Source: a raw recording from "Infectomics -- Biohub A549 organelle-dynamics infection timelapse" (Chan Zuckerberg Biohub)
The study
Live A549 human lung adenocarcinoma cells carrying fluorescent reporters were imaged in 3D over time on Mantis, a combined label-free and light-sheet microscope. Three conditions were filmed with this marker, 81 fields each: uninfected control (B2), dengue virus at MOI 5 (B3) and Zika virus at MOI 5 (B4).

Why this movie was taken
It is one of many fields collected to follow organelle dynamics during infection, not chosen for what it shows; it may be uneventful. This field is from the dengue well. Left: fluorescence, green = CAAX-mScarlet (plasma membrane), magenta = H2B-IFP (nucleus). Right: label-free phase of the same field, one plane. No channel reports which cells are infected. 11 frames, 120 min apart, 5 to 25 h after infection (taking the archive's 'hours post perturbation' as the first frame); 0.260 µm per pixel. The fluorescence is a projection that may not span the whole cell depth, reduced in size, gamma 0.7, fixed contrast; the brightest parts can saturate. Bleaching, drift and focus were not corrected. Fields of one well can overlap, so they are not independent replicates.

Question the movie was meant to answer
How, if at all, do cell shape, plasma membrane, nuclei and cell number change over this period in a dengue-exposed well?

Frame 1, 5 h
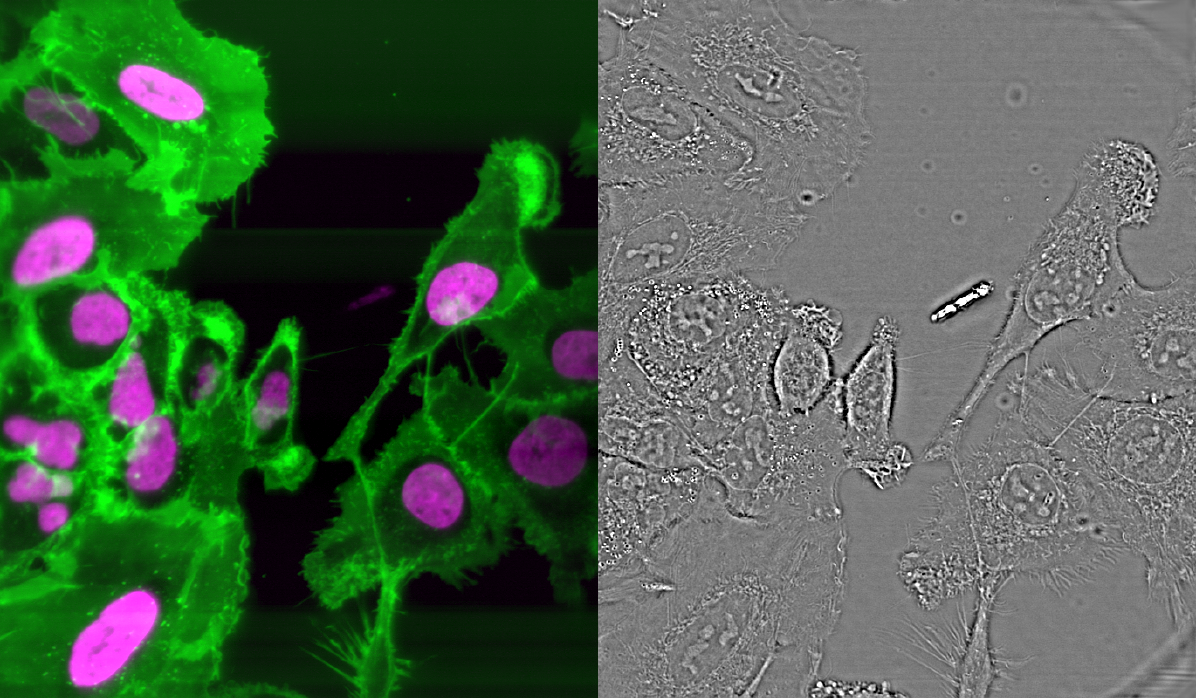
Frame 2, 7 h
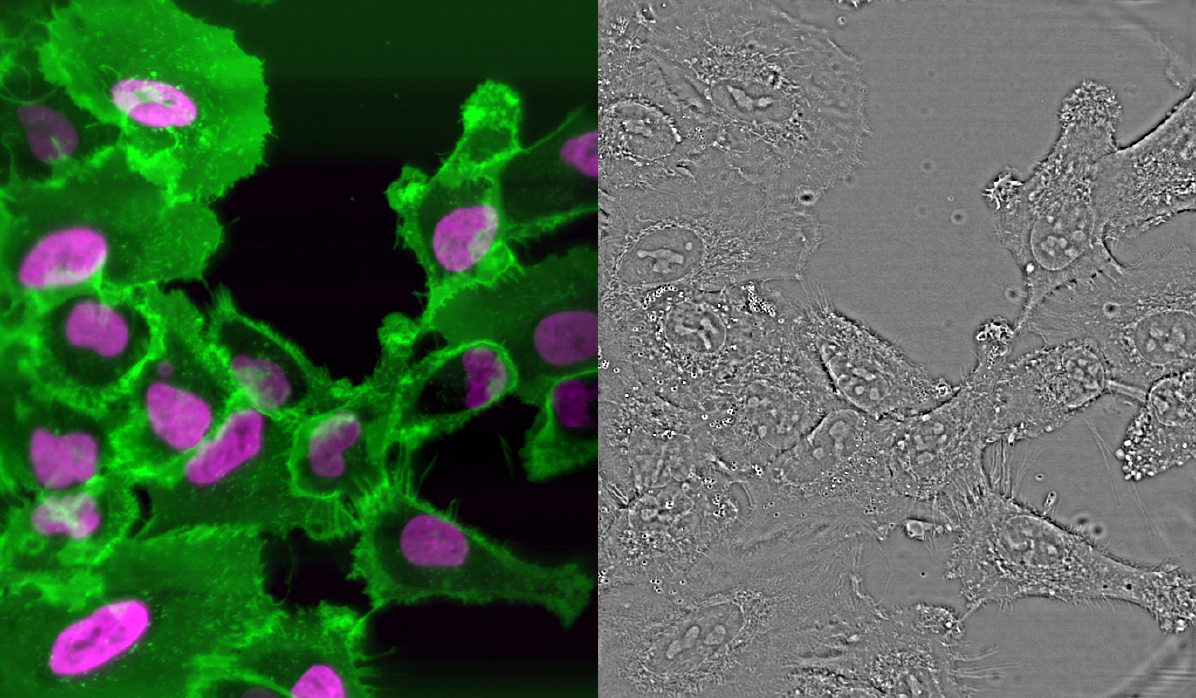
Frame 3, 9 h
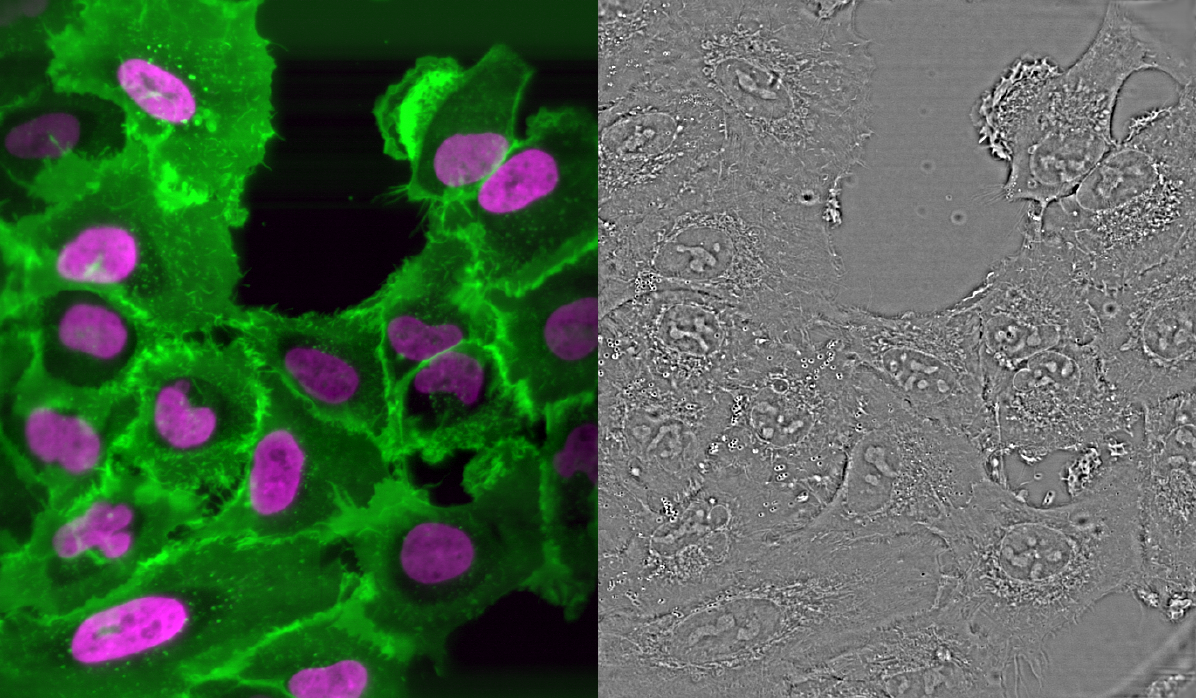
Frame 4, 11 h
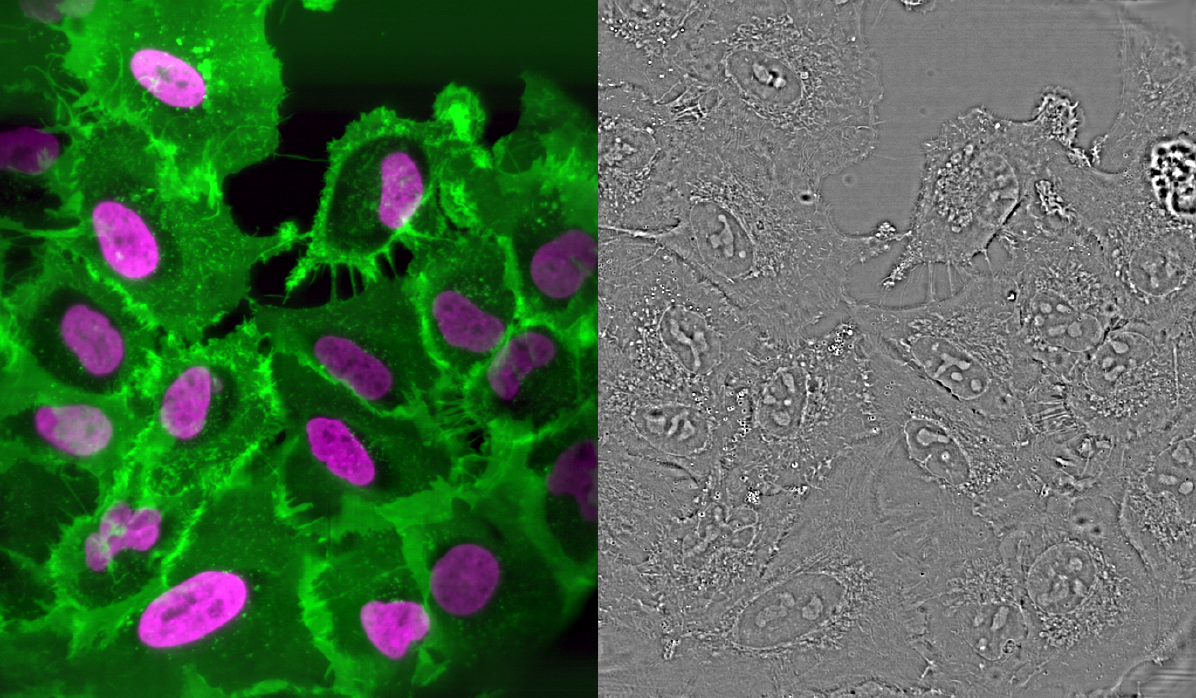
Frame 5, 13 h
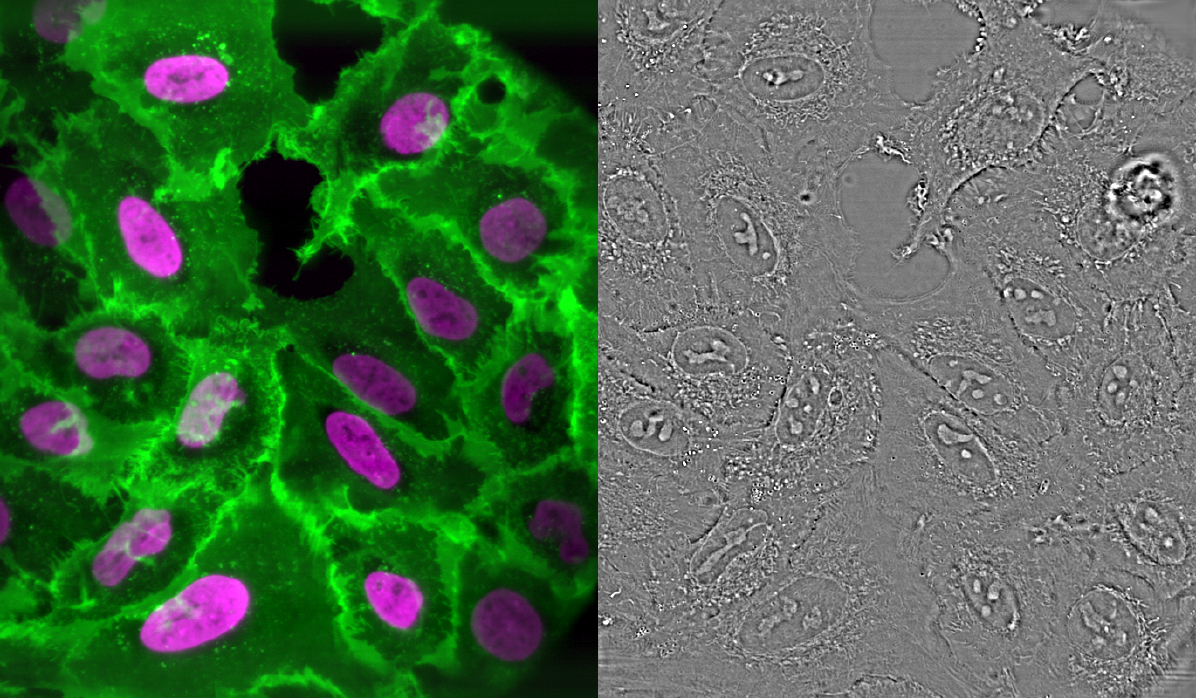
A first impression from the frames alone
A probable micronucleus persists for 20 h, becomes closely apposed to the main nucleus, and the main nucleus reshapes beside it. Seen: a small, sharply outlined, weakly H2B-positive body lies off the tip of the nucleus at 5 to 7 h. It lies in the notch of a kidney-shaped nucleus at 9 h and against the nuclear side from 11 h onward. The main nucleus rounds at 11 h, then becomes indented and lobed again by 21 h without an intervening mitosis. The body appears to grow from about 3 µm to 4 to 5 µm. Known: micronuclei can persist through interphase, and ruptured ones can recruit cGAS. Inference: the body may be swelling, or tethered to or pressing on the main nucleus. Weak H2B could mean little chromatin, decondensation or loss of envelope integrity. It was present at 5 h, so dengue need not be involved.

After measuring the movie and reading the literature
A micronucleus lasting 20 hours becomes wider
In one lung cancer cell from the dengue well, a small extra nucleus was followed for 20 hours as it came to rest beside the main nucleus and became about one and a half times wider; the one other such body that could be followed for long did not clearly widen, and similar bodies appear in the uninfected and Zika wells.

Micronuclei are small extra nuclei formed when a chromosome or fragment is left out at division. No DNA, envelope or infection marker and no z-stack exists here, so content, envelope integrity, infection of this cell and true volume are untested.

The body is real: one body in one cell, H2B-positive in 11 of 11 frames, separate at 5 and 7 h, then beside the nucleus from 9 to 25 h. In phase it has a closed bright ring around a dark interior, with a bright boundary toward the nucleus. The ring is not distinguishable from background at 5 h, marginal at 7 h and clear afterwards. A bleb is unlikely, but a faint H2B neck at 5-7 h could be a thread or blur.

It widens about 1.5-fold: phase 3.4 to about 5.0-5.5 µm, H2B 4.0 to 6.3 µm, Spearman 0.89 for both. Edges stay sharp. Against this, the readouts disagree at 25 h, an earlier H2B fit gave weaker growth, and H2B spill from the nucleus could inflate the contour. H2B dims mostly with the whole field; relative to the nucleus it rises to 13 h and then falls, while turning rim-bright.

Could the projection have made this? The contact and rim pattern are projected, and a body flattening in a spreading cell would look wider. The single phase plane shows ring and nucleus together, which supports the contact and width, not the volume.

The nuclear reshaping is real (solidity 0.98 at 11 h, 0.89 at 21 h) but not tied to the body. Lobes form on the far side too, and 32 of 67 late nuclear sightings in this field are lobed. One other dengue field showed no rise, so no dengue effect is claimed.

Similar dim bodies occur in 4 of 5 other movies, including both uninfected ones. In the Zika movie a mitotic cell yields bridged daughters, each with such a body. One was followed from 9 to 25 h: it persisted beside its nucleus but stayed near 4 µm. Persistence thus holds in 2 of 2 long tracks and clear enlargement in 1 of 2.

The record has no paper. The nearest work opened, PMC7502055, reports that most micronuclei persist without alterations; PMC2851613 reports stability for up to a cell cycle. What remains is one size trace, and I read passages, not whole papers.

Verdict: a well-measured example of a known structure. Volumes from the stacks, over many cells in all three wells, would decide whether the widening is growth.

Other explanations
1. Flattening as the cell spreads: the body widens without volume gain. For: the main nucleus widens 1.4-fold in area too, and H2B dims. Against: body area about doubles. Not excluded; about 35%.
2. Defocus, blur or fit drift: against, sharp edges and agreement of two channels; for, the last-frame disagreement and H2B spill from the adjoining nucleus, which can inflate the contour; about 8% for the whole widening.
3. Bleb or herniation: against, a gap at 5-7 h and a bright nucleus-facing boundary. For: the nucleus tapers toward the body at 5 h and a low-level H2B contour joins the two at 5 and 7 h, which could be blur or a thin thread; about 7%.
4. Vacuole, inclusion or engulfed debris: against, H2B at about a third of nuclear density throughout; for, dark phase interior; about 3%.
5. Envelope rupture: weak, hollow H2B fits; a smooth closed ring without abrupt collapse argues weakly against. Cannot tell.
6. The body deforms the nucleus: lobed nuclei (solidity <0.94, per-nucleus half-maximum threshold) go from 14/51 early to 32/67 late in this field, so lobing is common without such a body. Other fields early to late: B3_002007 16/60 to 16/60, B3_005000 18/32 to 21/40, Zika 12/41 to 22/51, uninfected 21/66 to 16/49 and 17/39 to 14/66. These are repeated sightings of the same nuclei. A fixed-threshold version had suggested 0.55-0.57 late in all three dengue fields; that did not hold for B3_002007, so no dengue effect on nuclear shape is claimed.

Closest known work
Nearest, opened at passages: PMC7502055, H2B-GFP HeLa imaged up to 96 h; the abstract says most micronuclei persisted without any alterations. Same: long persistence in live H2B cells. Differs: etoposide, HeLa, fate categories; here one body widens. What is left as new is only that one size trace.
PMC2851613 (passages): H2B-GFP HeLa with hydroxyurea; micronuclei from lagging chromatids or bridges, stable for up to one cell cycle. Same persistence, and same kind of origin as the Zika-movie case; no size trace in passages read.
PMC8605325 (passages; abstract): size correlates with lamin B1 and pore density; no growth curve in passages read.
PMC9894866 (passages): rupture and cGAS; no swelling in passages read.
PMC8080619 (passages): review of rupture and import defects.
Abstracts only: PMC3206950, micronuclei by interphase budding; PMC13258145 and PMC13761373, bridges and nuclear blebs; PMC7354628, flavivirus protease cleaves nucleoporins, no micronuclei in the abstract.

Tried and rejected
First circle fits drifted into the main nucleus at 9 and 13 h; a second gave 3.25 µm at 7 h and 4.29 µm at 25 h for H2B, a weaker growth with a fall at the end. Replaced by a contour fit that omits the nuclear side plus a phase-ring fit. Zika fits at 15-19 h fail near the nucleus and are not used. Nuclear and gap values in a check picked wrong objects in several frames. Fixed-threshold lobing was replaced by a bleach-independent one, which removed the apparent agreement of the dengue fields. Integrated H2B is not claimed: projection type, black point and spill are unknown.

